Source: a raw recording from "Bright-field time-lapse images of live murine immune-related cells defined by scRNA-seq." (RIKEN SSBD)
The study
Single live mouse cells were filmed in bright field, then isolated with an automated cell picker and profiled by single-cell RNA sequencing, which gave each cell its type. One set covers three cell lines (T cell, leukemia, hematopoietic progenitor), the other primary blood mononuclear cells (CD4+ T, CD8+ T and B cells).

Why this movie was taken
It is one of many single-cell recordings in a collection pairing label-free images with sequencing-defined type; it was not selected for any event. This cell was typed as leukemia line; the three lines were imaged as a mixture (inferred from the file name). Nikon Ti2-E, 20x objective, one focal plane, no fluorescent marker; grey levels are optical contrast and depend on focus. 30 frames, 1 min apart, 0 to 29 min. The field is a 32 x 32 µm crop, enlarged 4x to 400 x 400 px (0.08 µm per pixel; original 0.32 µm), with one fixed contrast and no frames dropped or averaged. The crop appears re-centred on the cell each frame (inferred), so travel cannot be read. No treatment or stimulus is recorded; medium, temperature and substrate are unknown.

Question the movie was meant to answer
What do the outline, surface and internal texture of this cell look like over 29 min, and do they change?

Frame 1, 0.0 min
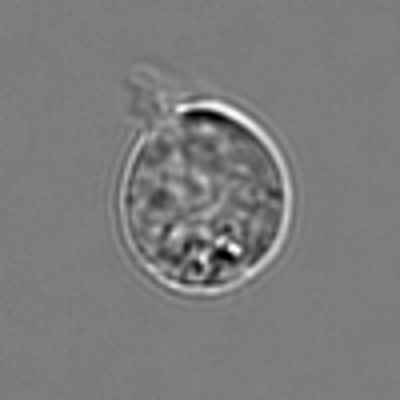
This is a single mouse leukemia-line cell, an immature type of blood cell. When such a cell is round, the actomyosin cortex under the membrane is probably holding surface tension against internal pressure; other cells of this line recorded in the same way can be elongated and strongly protrusive, so roundness is a state of this cell and not a fixed trait of the line. A large nucleus usually fills most of the cell, leaving a thin cytoplasm for mitochondria, lysosomes and lipid droplets. Actin can push out ruffles or pseudopods, and blebs form where membrane detaches from the cortex. With no stimulus recorded, the movie probes baseline behaviour: how stable the outline is, and how much surface and contents rearrange within half an hour. The sequencing supplies the cell's identity; contrast here comes only from refractive index and focus.

At the start the cell is rounded, about 14-15 µm across, with a smooth, continuous border over most of its circumference, consistent with an intact, tense cortex. One sector breaks the symmetry: a thin, low-contrast projection extends about 4-5 µm outward where the rim is interrupted. It is probably a ruffle or thin pseudopod, though a collapsed bleb or attached debris could look similar. Strongly refractile granules, perhaps lipid droplets or lysosomes, cluster near the roughly opposite pole. The finer mottling elsewhere may include the nucleus, but no nuclear boundary is clear. This arrangement suggests polarity, but one frame cannot establish it.

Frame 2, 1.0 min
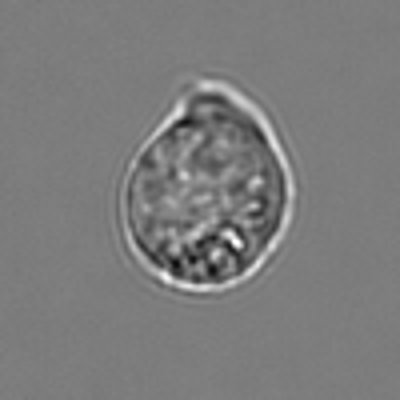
The cell has remodelled its surface within a minute: the thin projection has mostly gone, leaving at most a faint fringe, the border there is closed, and a blunt bulge now rises from the neighbouring cortex. The bulge is about 4 µm wide, with a sharp notch on one side, and the flanks straighten toward it, making the cell pear-shaped and roughly 17 µm long. Such fast replacement favours a ruffle or pseudopod over attached debris, although drifting debris is not excluded.

The smooth, granule-poor bulge could be a bleb, with pressure pushing cytoplasm through a weakened cortex, or a blunt actin-driven pseudopod. The tapered flanks suggest that contraction also shapes the cell body, but without an actin marker these cannot be separated.

The refractile granules remain at the opposite pole while shifting among themselves. Simple in-plane rotation therefore does not explain the moved protrusion, and the front-back arrangement has lasted one minute, modestly supporting polarity.

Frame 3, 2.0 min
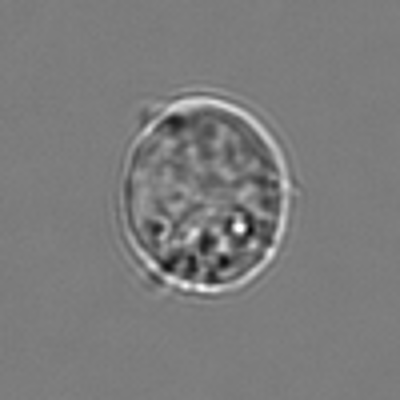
The cell has taken back its bulge and rounded up within a minute, probably because actomyosin contraction and surface tension pulled the protruded cytoplasm into the body. The notch and straight flanks are gone, leaving a continuous, slightly oval border about 16 by 13.5 µm. In other cells, blebs retract on this timescale as cortex reassembles beneath the membrane, but small pseudopods can do so too, so the choice stays open. A dark patch persists just inside the former notch, perhaps folded membrane or locally dense cortex.

The surface is not wholly quiet: faint projections, about 1-2 µm long, appear outside the rim near that patch, on one flank and near the granule-rich pole. They could be small ruffles or filopodia, though they are close to the resolution limit.

The granules have rearranged, with one now a compact bright spot, partly perhaps a focus effect. They still occupy the same pole, so this internal asymmetry has outlasted the bulge; a large nucleus excluding them from the other side could explain it without migratory polarity.

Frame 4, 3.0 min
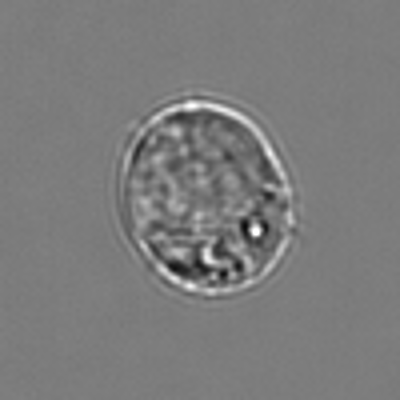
The cell has shifted its surface activity to another site: the flank beside the granule-rich pole now swells outward as a low shoulder, where a faint projection stood a minute ago. The border above it has straightened, while the rim across the shoulder is thin and interrupted, with a short bright-and-dark feature just inside. A local loosening of the cortex, or an early ruffle or bleb, could produce this. The former notch has smoothed and its dark patch has mostly faded, so that patch was probably transient membrane or cortex structure left by the retraction.

The compact refractile granule, probably the same one, has moved about 1.4 µm toward the shoulder. Cytoplasm flowing into it could carry the granule, though slight rotation or motor transport could too. The other granules have merged into curved shapes, but remain behind a sharper line crossing the cell. That line may be the nuclear edge, modestly supporting exclusion of granules by the nucleus. With protrusions now arising on different sides, stable migratory polarity looks less likely.

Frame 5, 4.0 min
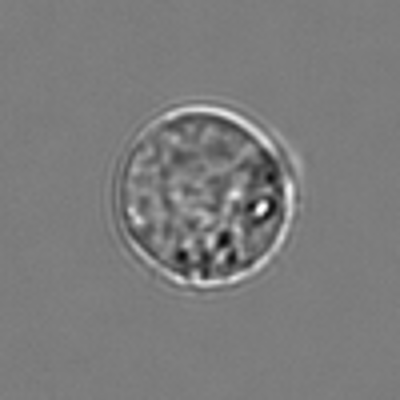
The cell has absorbed the shoulder and pulled itself almost circular, about 14 µm across, against roughly 15 by 13.5 µm a minute ago. The rim is continuous again where it had been thin and interrupted, probably because the cortex regained even tension there. This is a second cycle of local swelling and recovery within minutes, at a different site from the first bulge. The surface is still not fully quiet: a faint wisp, perhaps a small ruffle, lies just outside the rim above the former shoulder.

The compact granule has moved nearly 2 µm along this flank, away from the granule-rich pole, and a dark spot near the rim has shifted the same way. Their shared direction fits partial rotation or cortical and cytoplasmic flow better than motor transport of one granule. The remaining granules have separated into discrete spots, and the line crossing the cell is gone, so reading it as the nuclear edge is now weaker, though tilt or focus could have hidden it.

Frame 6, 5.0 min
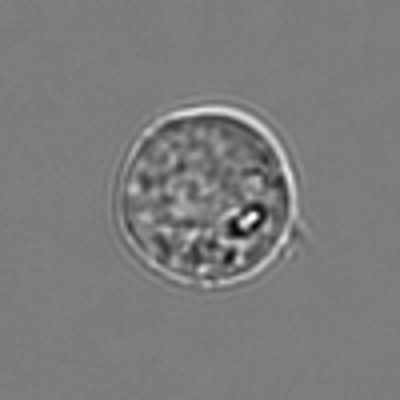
The cell holds its round shape, still about 14 µm across with a continuous rim, so cortical tension looks evenly balanced for now. Small-scale surface activity persists: the faint wisp is gone, and a thin, spike-like projection about 1-2 µm long now stands out from the same flank, nearer the granule-rich pole. It is probably a filopodium or the edge of a small ruffle, although a loose strand is possible.

Inside, the compact granule has reversed, moving about 1.4 µm inward and back toward the granule-rich pole, while a dark granule near that pole barely moved. This weakens my earlier preference for partial rotation and better fits local flow or motor transport. The granule now looks elongated, perhaps because it has met a neighbouring granule that is no longer separate; tilt or focus could also do this, and fusion cannot be inferred. A faint boundary again separates the coarse granules from the finer-textured region, modestly reviving the idea that the nucleus excludes them.

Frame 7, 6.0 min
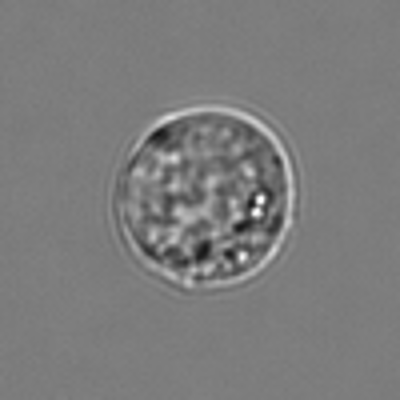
The cell keeps its round shape, still about 14 µm across, so cortical tension continues to balance internal pressure while the contents keep moving. The spike-like projection has gone within a minute, which suits a short-lived filopodium or ruffle better than a fixed strand, though a loose strand could have drifted off. A tiny bump on the rim at the granule-rich pole and a new dark patch beneath the membrane on the opposite side suggest continued local remodelling, but focus could contribute to both.

The elongated granule now resolves into two bright spots about 1.1 µm apart, so it was probably two neighbouring organelles close together; this weakens fusion, although one organelle dividing or a focus change remains possible. The pair has moved about 1.4 µm back toward the flank while the dark granule near the pole stayed put, again favouring local flow or motor transport over whole-cell rotation. The internal boundary has faded again, leaving the nuclear edge unconfirmed.

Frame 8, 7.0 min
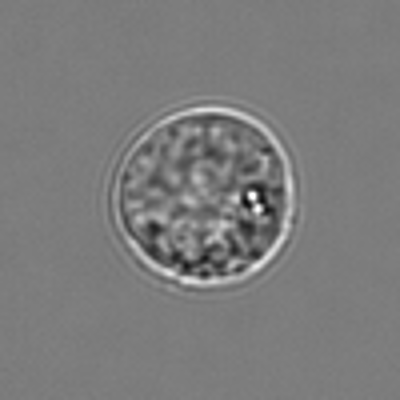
The cell stays round and about 14 µm across, and its border now looks more even: the rim opposite the granule pair has regained contrast, the small bump at the granule-rich pole has flattened to a slight step, and the dark patch beneath the membrane is gone. This fits brief local cortex remodelling without loss of overall tension, although a small focus change could also even out the rim.

The two bright granules remain about 1.1-1.2 µm apart while their shared axis turns by roughly 40° and their midpoint moves only about 0.4 µm. They are probably neighbouring organelles held together by a tether or crowded cytoplasm, turned by local flow or motor forces. The persistent pair further weakens fusion.

The single bright granule and the large dark granule near the pole can no longer be identified; small dark spots now line the membrane there. Organelle movement, cell tilt or focus could explain this, and without that landmark whole-cell rolling is harder to exclude. No nuclear edge is clear.

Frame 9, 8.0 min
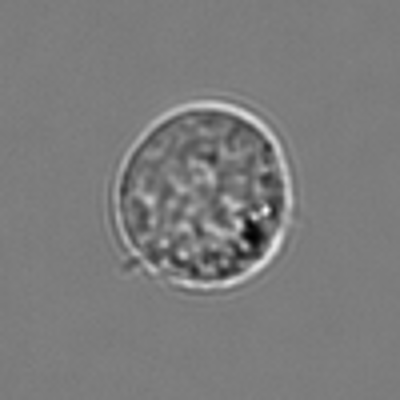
The cell reopens its surface after several quiet minutes. A faint projection about 1-2 µm long now stands outside the rim beside the granule-rich pole, on the side away from the bright pair, and the border next to it is thin and broken. A small ruffle or filopodium over locally loosened cortex would fit, though debris touching the cell is possible. The body lengthens only slightly, to about 14.5 by 14 µm, so overall tension is largely kept.

The bright granules stay about 1.1 µm apart while their axis swings by roughly 80-100° and their midpoint moves about 1 µm toward the pole. Their steady spacing strengthens the case for tethered neighbours, turned by local flow or motor forces. The inner one has dimmed, perhaps because the pair tilted out of focus.

A dark body about 2 µm across now lies beside them. It could be the dark granule lost a minute ago, a cluster of organelles, or material newly in focus. Coarse granules again border a finer-textured region, modestly supporting nuclear exclusion, but no nuclear edge is clear.

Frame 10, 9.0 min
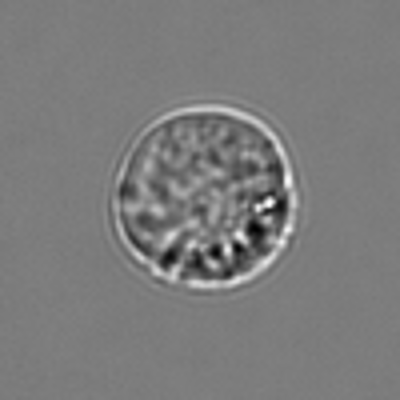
The cell has taken in or lost its faint projection, while the rim beneath it remains slightly notched and broken. A small ruffle or filopodium retracting over cortex that is not yet even would explain this, though drifting debris is not excluded. Small bright beads now interrupt the rim on the flank beside the granule pair, perhaps microscopic folds. The body stays near 14.5 µm and round, so overall tension holds.

Organelles at the granule-rich pole now form a crescent: several dark bodies, about 1-1.5 µm across and separated by bright streaks, line up between the membrane and a finer-textured interior. This gives more support to a large nucleus confining organelles to one side, but their joint rise in contrast could be partly focus.

The bright pair stays about 1 µm apart, roughly keeps its axis and moves about 0.6 µm away from the pole, while the larger dark body moves about 0.4 µm the same way. Moving together, they could be carried by shared cytoplasmic flow or a slight turn of the cell, so this step does not single out transport of individual organelles. The inner granule is bright again, so its earlier dimming was probably tilt or focus.

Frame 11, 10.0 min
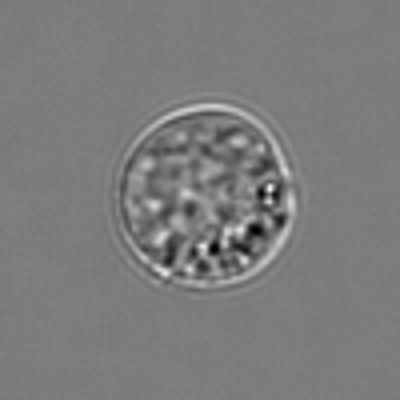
The cell evens out part of its surface while starting a small distortion elsewhere. The notch at the granule-rich pole has narrowed to a bright point, and the beads on the neighbouring flank have largely smoothed away, as expected if cortical tension flattens small folds. Beside the bright pair, however, the flank has straightened and the rim steps outward over a faint gap, forming a very low shoulder. Uneven cortical tension or a starting ruffle could explain it. Overall shape holds at about 14-14.5 µm.

The bright pair turns by roughly 55° and moves about 0.9 µm farther from the pole, still about 1.1 µm apart, while the large dark body stays put. This again supports tethered neighbours moved locally.

The organelle crescent persists, but its dark bodies now look smaller and more broken up. The interior looks coarser, with pale patches about 1 µm across, so texture alone is weaker evidence for a nucleus there; a focus change could contribute to both.

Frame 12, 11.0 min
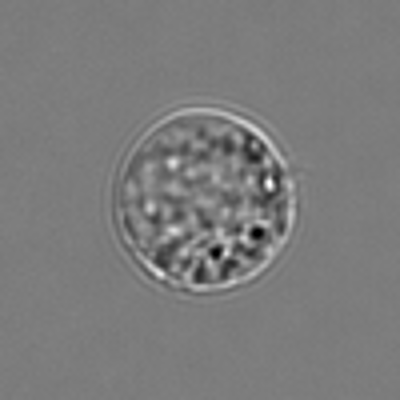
The cell keeps its overall shape, about 14-14.5 µm across, but cortical tension is still slightly uneven. The flank beside the bright granules is straighter over a longer stretch, and the step where it meets the low shoulder persists, with a thin, interrupted rim and a faint wisp just outside. The shoulder has not grown, so a stalled ruffle or slack cortex is more likely than an expanding bleb. At the granule-rich pole, the bright point has spread into a short, flattened rim segment beside a small step.

The bright pair now appears as one elongated spot, about 0.9 µm farther from the pole. The partners probably overlap after tilting or moving closer; the pair separated after a similar view earlier, so this is not evidence of fusion. Two dark bodies, now more sharply rounded, keep their spacing of about 3.6 µm and barely move, again pointing to local transport.

A granule ringed by dark material stands out farther along the flank, through movement or focus. If organelles extend that far, they are less confined to the pole than I suggested.

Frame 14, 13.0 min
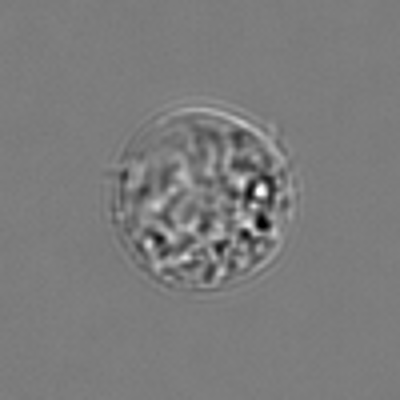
The cell's surface is becoming active again at separate sites while cortical tension keeps the body round at about 14-14.5 µm. By 13 min a wisp about 1 µm long stands outside the rim above the bright granules, and another faint projection appears on the opposite flank. They are probably small ruffles or filopodia, and their opposed positions argue further against one stable leading edge. The rim has lost about half the contrast it had at 9 min while the body keeps its size, so a focus or height change is likely and may exaggerate how irregular the cortex and contents look.

The bright pair hardly moves at first, then shifts about 1.2 µm inward and toward the granule-rich pole. A dimmer spot is visible again about 1 µm away, compatible with two neighbours that overlapped at 11 min, though it could be another organelle or an optical fringe. The large dark body, previously nearly still, moves about 0.9 µm toward the pair, closing their gap from 4 to 2.5 µm; opposing movements favour local transport or flow over rotation. The finer-textured region now carries curved streaks, and no nuclear edge is clear.

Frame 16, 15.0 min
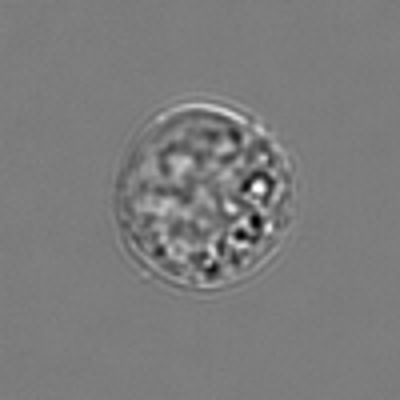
The cell has withdrawn or lost both thin projections by 14 min, and its body stays about 14-14.5 µm across, so this looks like another short cycle of ruffles or filopodia over a cortex that keeps its tension. By 15 min it is uneven again: the rim above the bright granule, where one wisp stood, breaks into beads and a slight step. Repeated disturbance along this flank suggests locally weaker cortex or recurrent actin activity. The rim has not recovered the contrast it lost, and it nearly vanishes on the opposite flank, so the focal plane probably now cuts the cell at another height.

Inside, organelles form a clearer crescent from the bright granule along the flank to the granule-rich pole, while the curved streaks elsewhere give way by 14 min to soft pale patches over a broad region. A large nucleus could produce this, with patchy chromatin beneath, but the changed focus could reveal the same arrangement without any sorting, and no complete edge is seen.

The bright granule and large dark body each shift less than 1 µm, so their earlier approach has stalled. The bright granule's dim partner is no longer certain; a spot 2.7 µm away at 15 min could be it or another organelle, so a lasting tether is less secure.

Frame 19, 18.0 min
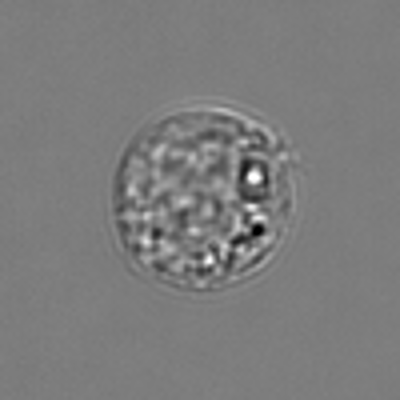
The cell repeats a ruffle-like cycle at its most active flank while cortical tension keeps the body at about 14-15 µm. The rim above the bright granule is smoother at 16 min, opens into a faint fringe about 1-2 µm wide at 17 min, then draws back by 18 min, leaving a small wisp and a hooked, folded border. Recurrence here strengthens the case for locally weak cortex or repeated actin activity.

The bright granule first slides about 0.7 µm along the flank by 16 min, then moves about 0.9 µm outward as the fringe appears, and returns inward by 1.3 µm as it retracts. Local cytoplasmic flow could couple the last two movements, although motor transport remains possible. The large dark body mostly moves less, and their gap widens from 2.7 to 4.3 µm, reversing the earlier approach.

A dim spot stays about 1 µm from the bright granule, so the separate spot at 15 min was probably another organelle; an optical fringe could mimic this partner. Coarse organelles now spread farther around the periphery, compatible with a large central nucleus, still without a clear edge.

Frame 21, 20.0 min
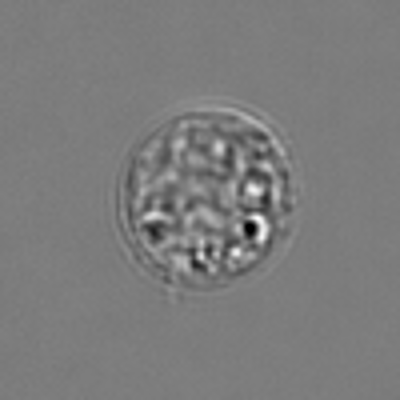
The cell shifts its surface activity along the active flank. At 19 min the rim above the bright granule opens again into a faint fringe; by 20 min that stretch has closed smoothly, while weak irregularities remain lower down the flank. A new projection, about 1-1.5 µm long, emerges at the granule-rich pole, on the side away from the bright granule. It stands some 4-5 µm along the border from the one seen at 8 min, so it is probably a new site and not a return to the old one. Short-lived ruffles or filopodia over intact cortical tension would fit, although debris is possible.

The bright granule moves about 0.5 µm per minute toward the large dark body, which moves less, narrowing their gap from about 4.3 to 3.2 µm. Because it did not move outward from its earlier peripheral position when the fringe reopened, my earlier link between granule movement and protrusion-driven flow is weaker; motor transport or independent flow also fits. It dims by 20 min, probably through tilt or focus, and its partner is unclear.

On the opposite flank, a dark spot becomes prominent beneath a bright cap and stays nearly in place, perhaps an organelle entering focus.

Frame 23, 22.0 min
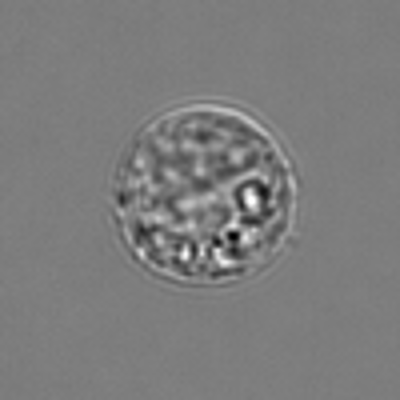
The cell tightens most of its surface again while its contents turn and regroup beneath it. By 21 min the projection near the granule-rich pole is gone, and by 22 min the active flank has a nearly continuous border with only a tiny wisp lower down. Cortical tension keeps the body near 14.5 µm. The opposite flank now has a broken rim and a dark spot at the membrane, perhaps a new local fold or early ruffle.

The large dark body, usually the slower organelle, moves about 1.0 then 0.6 µm, toward a smaller dark neighbour in the polar cluster, and the bright granule shifts about 0.4 µm per minute. Both turn the same way around the cell centre, by roughly 20° and 15°, so part of this movement is probably shared, from a slight roll of the cell or a circling flow of cytoplasm, with smaller independent shifts on top. The dark body looks smaller by 22 min, through tilt, focus or rearrangement.

A pale line now runs inward from above the bright granule, separating fine mottling from the coarse organelles. It could be part of the nuclear edge, modestly strengthening nuclear exclusion, but similar lines faded before.

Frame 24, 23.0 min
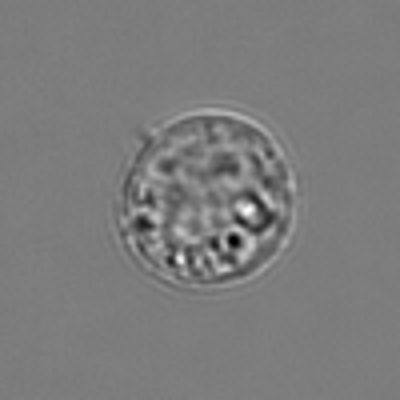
The cell restores its cortex where the opposite flank was broken and makes a small new protrusion farther along that side. The dark spot at the membrane is gone and the border is more continuous, while a wisp about 1 µm long now stands outside the rim, probably another ruffle or filopodium. The tiny wisp on the active flank has also gone. The body stays round at about 14 µm, so overall tension holds.

Near the granule-rich pole, on the bright granule's side, a smooth band up to about 1.5 µm wide now separates the organelles from the membrane. It may be organelle-free cortical cytoplasm or a very shallow bleb, though focus could clear it too.

The contents keep turning the same way: the bright granule, the organelle on the opposite flank and the fine mottling all advance by about 6-10° around the cell centre, while the large dark body shifts only about 0.4 µm. A small roll or circling flow therefore continues, with the dark body lagging, and the gap between it and the bright granule narrows from 3.3 to 2.7 µm. A dimmer extension beside the granule could be its partner. The pale line is gone, weakening it as a nuclear edge, yet coarse organelles now border the finer interior on both flanks and the pole, still compatible with a large nucleus.

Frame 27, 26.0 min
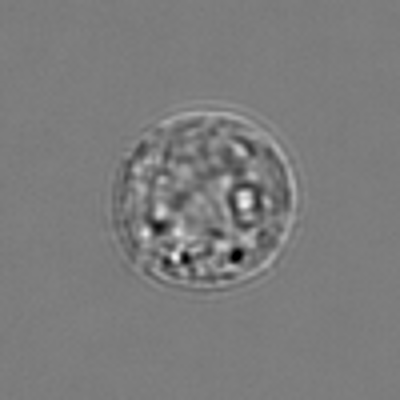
The cell clears its small protrusion, briefly loosens its active flank and seals it again, all on a body that stays round at about 14-14.5 µm. The wisp on the opposite flank is gone by 24 min. By 25 min the rim beside and above the bright granule is broken by a low bump with a dark spot beneath it, and by 26 min that border is smooth, as expected for a short-lived ruffle or small bleb.

The bright granule and large dark body separate from 2.7 to about 4.4 µm, mainly in two steps, at 23-24 and 25-26 min. The dark body moves toward the polar membrane, roughly 0.5 µm per minute, while the granule drifts away from the pole, so their earlier approach has reversed again. Local flow or motor transport fits. Organelles and mottling now occupy much of the smooth band near the pole, so it was probably a temporary clearing, though focus may contribute.

A dimmer lobe about 1.2 µm from the granule's bright core could be a persistent partner or an optical fringe, since the core and its dark ring look broader than in the first minutes, as they would out of focus. The interior texture keeps changing without a stable nuclear edge.

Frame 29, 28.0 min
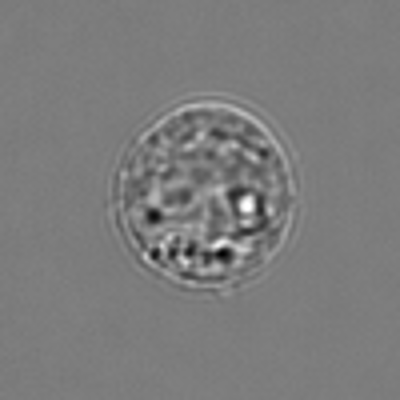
The cell keeps a nearly round body, about 14 by 14.5-15 µm, while small distortions move around its cortex. At 27 min the border below the bright granule straightens into a slight step; by 28 min the rim nearer the granule is faint and beaded, and the opposite shoulder has flattened. A tiny wisp outside the granule-rich pole, faint at 27 min, is clearer at 28 min. Uneven cortical tension with a small ruffle or filopodium could explain these changes.

Polar organelles draw into a row: the large dark body slides about 0.5 µm per minute along the membrane toward smaller dark bodies, until about five line up over 5.5 µm. By 27 min it moves while the bright granule shifts less, as local transport or flow would produce. From 27 to 28 min most of the slide is shared: the dark body, the bright granule, the flank organelle and the fine texture turn together by roughly 4-8°, and the granule's gap to the dark body stays near 4.4 µm. A slight roll of the cell or circling cytoplasm fits this minute better than transport of one organelle. A large nucleus could confine the row to a shallow band, though its edge remains unseen. Focus may sharpen the row, since the flank organelle blurs and then becomes compact. The granule's dimmer lobe persists, but optical fringing could mimic a partner.

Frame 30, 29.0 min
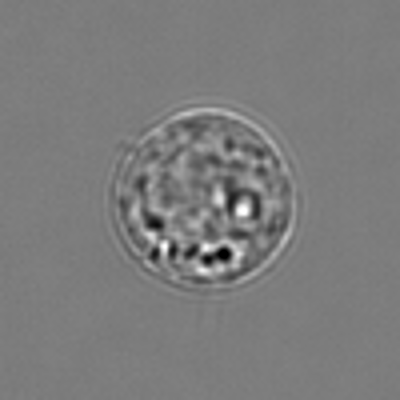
The cell ends the recording by evening out its outline: its 14 by 15 µm body rounds to about 14.3 µm, the faint, beaded active flank regains a smooth border, and the wisp at the granule-rich pole disappears. Recovering cortical tension fits. Remodelling has not stopped, because the opposite shoulder now has a weak rim with a faint wisp outside, and very faint straight streaks reach about 3 µm beyond the granule-rich pole, perhaps a thin filopodium or retraction fibre.

The polar row holds at five dark bodies over about 5.5 µm, and the large one, which had been sliding, is now nearly still. Crowding or tethering may have stalled it, while the darker neighbour probably reflects focus. The flank organelle shifts about 0.5 µm toward the row and elongates. The bright granule moves about 0.5 µm and its dimmer lobe is no longer clear; a dim spot about 2 µm away on the other side is too far to be the same lobe, so the persistent partner I inferred is less secure.

Over 29 min the cell stayed intact and mostly round, with brief, scattered protrusions and organelles that moved partly together and partly on their own. The polar bias supports nuclear exclusion only indirectly, as no stable nuclear edge appeared.

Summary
This leukemia-line cell probably stays round because its actomyosin cortex balances internal pressure, while local weakening or actin growth lets the surface protrude. The largest changes came first: a 4-5 µm thin projection at 0 min, a blunt bulge that made the cell pear-shaped at 1 min, withdrawal by 2 min, and a shoulder on another side at 3 min. By 4 min the cell was almost circular, and it then stayed about 14-15 µm across. Small ruffle- or filopodium-like wisps and rim breaks kept appearing, often for a minute or two, especially on the flank beside the bright granule (10-19, 25 and 28 min). Inside, granules moved by up to about 1.9 µm per minute. Some steps were opposed, as at 12-13 min, which fits local flow or motor transport; others were shared, with the contents turning the same way around the cell centre at 20-23 and 27-28 min, which fits a slight roll or circling cytoplasm. The bright granule, about 5.5 µm from the centre at 17 min, lay only about 3.3 µm from it at 26-29 min. Coarse organelles remained biased toward one pole, forming a crescent at 9-10 min and a row of five dark bodies by 28-29 min. A large nucleus could confine them, but no stable nuclear edge appeared.

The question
The movie answers the question partly. The outline is nearly round and intact; it changed strongly at 0-3 min and only slightly after 4 min (compare 0, 5, 10, 20 and 29 min). The surface is mostly smooth, with brief projections about 1-2 µm long, as at 5 and 20 min; at 29 min only a faint wisp and very faint streaks about 3 µm long lie outside the rim. The interior is finely mottled, with coarse refractile organelles toward one pole, and their arrangement changes throughout. Texture is the least certain part: between 9 and 13 min the rim lost about half its contrast and never regained its early level, although the cell kept its size, so the focal plane probably met the cell at a different height from then on. Early and late texture and rim sharpness should not be compared directly. One cell cannot show what distinguishes the leukemia line from the others; other recordings of this line include one round, quiet cell and two that are elongated and protrusive.

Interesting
1. The cell made its large protrusions only in the first 4 min. It could have been leaving a motile state, recovering from handling, or this could be chance. A handling effect shared by the whole line looks less likely, because two other cells of the line kept protruding for the full half hour; confidence is low, since few cells were compared. Filming many cells from known times after plating, with an actin and membrane marker, would test this and separate blebs from pseudopods.

2. One flank was disturbed repeatedly. It may carry weaker membrane-cortex attachment or recurrent actin activity. I am moderately sure of the recurrence, but not of the cause, and cell tilt or the lasting focus change could blur the site. Ezrin and actin imaging, with myosin or Arp2/3 inhibition, would help.

3. The organelles kept a polar bias while moving partly together and partly independently, ending in a row. This could reflect nuclear confinement or a microtubule-organised region, with slow rolling of the cell on top. I am fairly sure of the bias, less of the mechanism, because one focal plane cannot separate rolling from cytoplasmic flow. DNA, tubulin, lysosome and lipid dyes in confocal stacks, with a surface-attached marker and microtubule depolymerisation, would distinguish these.

